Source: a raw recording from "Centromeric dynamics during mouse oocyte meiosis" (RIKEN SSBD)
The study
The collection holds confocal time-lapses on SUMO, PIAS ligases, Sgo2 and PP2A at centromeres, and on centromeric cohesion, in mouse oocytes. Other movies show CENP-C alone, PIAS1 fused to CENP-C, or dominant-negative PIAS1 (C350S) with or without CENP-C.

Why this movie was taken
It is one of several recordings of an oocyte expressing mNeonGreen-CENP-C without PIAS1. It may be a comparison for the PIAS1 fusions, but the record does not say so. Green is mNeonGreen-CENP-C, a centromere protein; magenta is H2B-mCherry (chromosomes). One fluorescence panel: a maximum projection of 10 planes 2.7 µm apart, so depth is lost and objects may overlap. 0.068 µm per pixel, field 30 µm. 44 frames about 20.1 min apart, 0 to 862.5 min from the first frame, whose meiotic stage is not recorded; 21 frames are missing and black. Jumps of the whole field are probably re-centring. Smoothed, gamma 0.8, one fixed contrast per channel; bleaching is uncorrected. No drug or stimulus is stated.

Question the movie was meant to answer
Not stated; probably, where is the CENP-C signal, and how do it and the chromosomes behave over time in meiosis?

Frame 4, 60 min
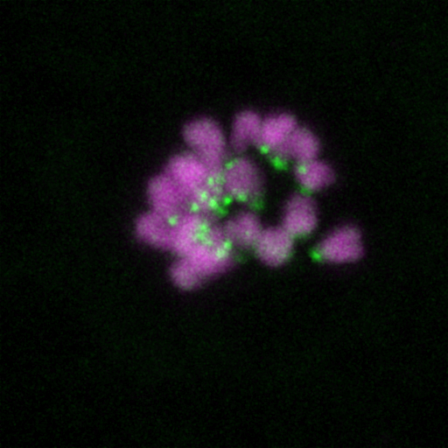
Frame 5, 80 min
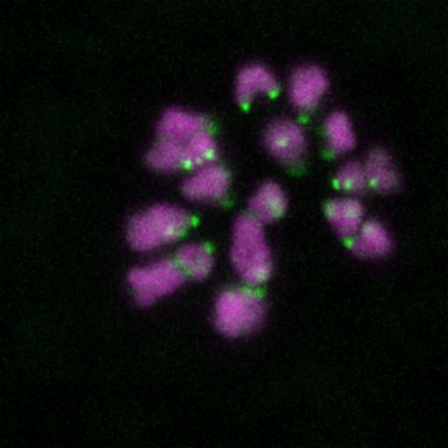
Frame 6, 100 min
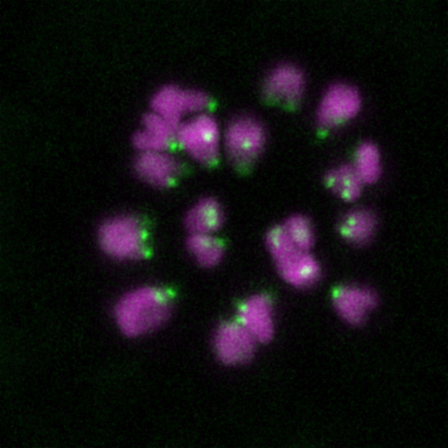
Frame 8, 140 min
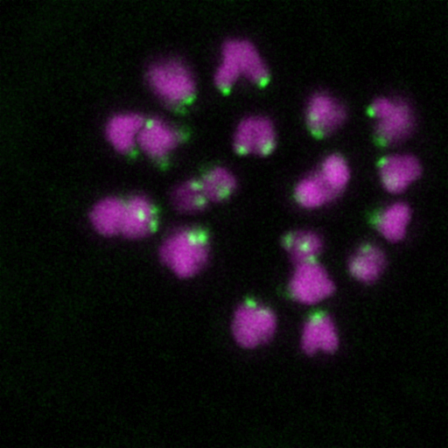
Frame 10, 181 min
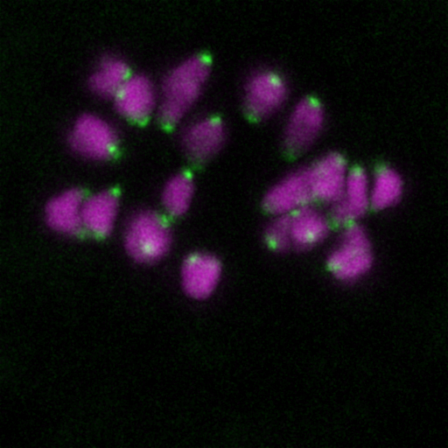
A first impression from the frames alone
The mNeonGreen-CENP-C arm coat is strong after condensation, lost in prometaphase I, regained at telophase I and lost again in meiosis II. mNeonGreen coats whole chromosomes at 60 min, is nearly gone from the arms by 221 min, returns strongly on both masses at 381 min and on the visible set at 401 min, and is largely gone at 522 min. Foci persist throughout. Bleaching cannot restore signal, and H2B does not show the same cycle, so tagged CENP-C probably changes how it partitions between arm chromatin and centromeres. Both strong phases fit expected low or still-rising CDK1 activity, but no kinase was measured. Excess expressed protein may exaggerate the effect.

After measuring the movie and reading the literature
Tagged CENP-C coats chromosomes twice during egg division
In mouse eggs made to carry a fluorescent version of a centromere protein, the protein also covers whole chromosomes soon after they condense, fades from the arms over hours, and briefly returned as the first division ended in all three eggs that were seen to divide.

The cause of what follows is untested: no kinase, expression dose or endogenous protein was measured, and no control without CENP-C divides.

CENP-C normally marks centromeres. In this oocyte the mNeonGreen-tagged protein also covers chromosome arms, and the coat comes and goes. With foci masked and H2B as reference, arm signal falls from 0.46 at 60 min to 0.10 at 320, rises to 0.61-0.81 at 381-401 min once homologues have separated, and is 0.13 at 521. Pixels matched for H2B brightness rise 5.5-8-fold. One visible set at 401 min carries twice the summed green of the whole set at 320 min, with half the H2B. Shifted masks never exceed 3.9, against 57-94 on chromatin. Foci persist and do not brighten. Projection, blur, contrast, bleed-through or bleaching cannot produce a change of this size.

The decline in meiosis I occurs in 4 of 4 other CENP-C movies. The return occurs in 3 of 3 oocytes that divide. L3 goes from 0.10 to 0.23 for a whole mass. In PIAS1-CENP-C L6 it begins as homologues separate and halves within 15 min after 482 min. Neither of the 2 oocytes that stay in meiosis I, L1 and L20, shows an abrupt return.

Some measurements go the other way. L6's polar-body set shows no coat and hardly any foci, perhaps because of depth. L6's rise is only about 2.4-fold, similar in factor to a slow, unreversed drift in undivided L1. Prophase does not fit a simple low-CDK1 rule: in L20 the coat jumps from 0.22 to 0.85 at condensation, whereas in L6 chromatin green is already high.

The best inference is that excess tagged CENP-C has a general chromatin-binding mode, suppressed in mature M phase and permitted again at meiosis I exit. CDK1 or phosphatases are plausible triggers; altered chromatin would explain the return as well. Dilution of a nuclear pool may explain part of the first decline, not the return.

The nearest paper opened, PMC8942963, shows cell-cycle-dependent CENP-C mobility and CDK1-favoured CENP-A binding in chicken cells. Bulk anaphase loading of chromatin proteins is known for RepoMan (PMC4703885). What is left as new is the reversible arm coat of tagged CENP-C in mouse oocytes. The source paper was unavailable, so it may already show this. A practical point for this dataset: in the one PIAS1-CENP-C movie opened, the fusion was not confined to centromeres at telophase I.

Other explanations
1. Compaction, overlap or foci blurred in a maximum projection (under 5% as sole cause in L7; perhaps 15% as a large part of the smaller rises in L3 and L6). Against in L7: H2B-matched pixels rise 5.5-8-fold and summed green per H2B rises about 4-fold.

2. Bleed-through, contrast, bleaching or depth (under 5%). Against: late bright H2B with dark arms, fixed contrast, foci not brighter at 401 min. Depth probably does affect the L6 polar-body set.

3. Dilution of a concentrated nuclear pool after nuclear breakdown (about 50% as a contributor to the first decline, under 10% for the whole cycle). For: local background in L20 falls with the coat, about 10 to 3. Against: no nucleus forms before the telophase return.

4. A change in chromatin rather than in CENP-C, such as mitotic histone phosphorylation lost or Aurora B leaving chromosomes (about 30%). Fits the return equally well; untested.

5. New protein made and loaded at telophase (about 10%). The return appears within 15-30 min in L6 and is half lost within 15 min, which favours redistribution; translation was not measured.

6. Excess tagged protein is required to see the coat (about 60%). Compatible with the cycle, but limits its physiological meaning.

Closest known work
Nearest opened: PMC8942963 (passages). GFP-CENP-C in chicken DT40 cells is mobile in interphase and immobile in mitosis, and CDK1 phosphorylation of CENP-C promotes CENP-A nucleosome binding. Same: CENP-C binding depends on the cell cycle. Different: kinetochore FRAP in somatic cells; the passages read report no arm coat, no telophase return, no oocytes. Left as new: a reversible arm coat of tagged CENP-C in mouse oocytes, returning at meiosis I exit in 3 of 3 dividing oocytes.

PMC6891089 (attempted for the underlying CDK1/CENP-C paper, not in the collection).

PMC10721191 (opened, passages): in Drosophila oocytes overexpressed CID spreads over chromatin and appears to recruit CENP-C. Different: needs ectopic CENP-A; no loss/return cycle described in the passages read.

PMC4703885 (opened, passages): RepoMan is recruited in bulk to chromosomes in early anaphase after CDK1 inactivation; a CDK1 inhibitor does so in prometaphase. Same general kind of event, different protein and cells.

PMC7438335 (abstract only): BAF is released from chromatin by phosphorylation and rebinds at mitotic exit, with a centromere fraction protected by CENP-C/PP4. Similar arm-release, centromere-retention logic; different protein.

PMC13679647 (opened, passages): CENP-A/CENP-C in mouse oocytes; the passages read have no arm coat.

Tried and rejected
- A low-percentile arm measure gave the same cycle and was replaced by the foci-masked one.
- Summed green is used for telophase only; a maximum projection undercounts diffuse prophase nuclei.
- PIAS1dn L36 was rejected as a control for the telophase return: it does not divide, is not free mNeonGreen, and its green is clipped to black for the first hours after nuclear breakdown. It shows only that there is no strong coat then.
- L6 polar-body chromosomes were first used as a bleed-through control; rejected, because their foci are also nearly absent, so depth may dim all green.
- L6 values after 512 min were not used: the largest object may be the polar-body set or scattered chromosomes.
- L3 begins after condensation (0.25 in its first frame), so its early peak is missed.
- Missing experiments: CDK1 reporter or inhibitor, mRNA dose series, free mNeonGreen through telophase, endogenous CENP-C staining.
- All 10 searches were used, open papers only; absence in print is weak evidence.

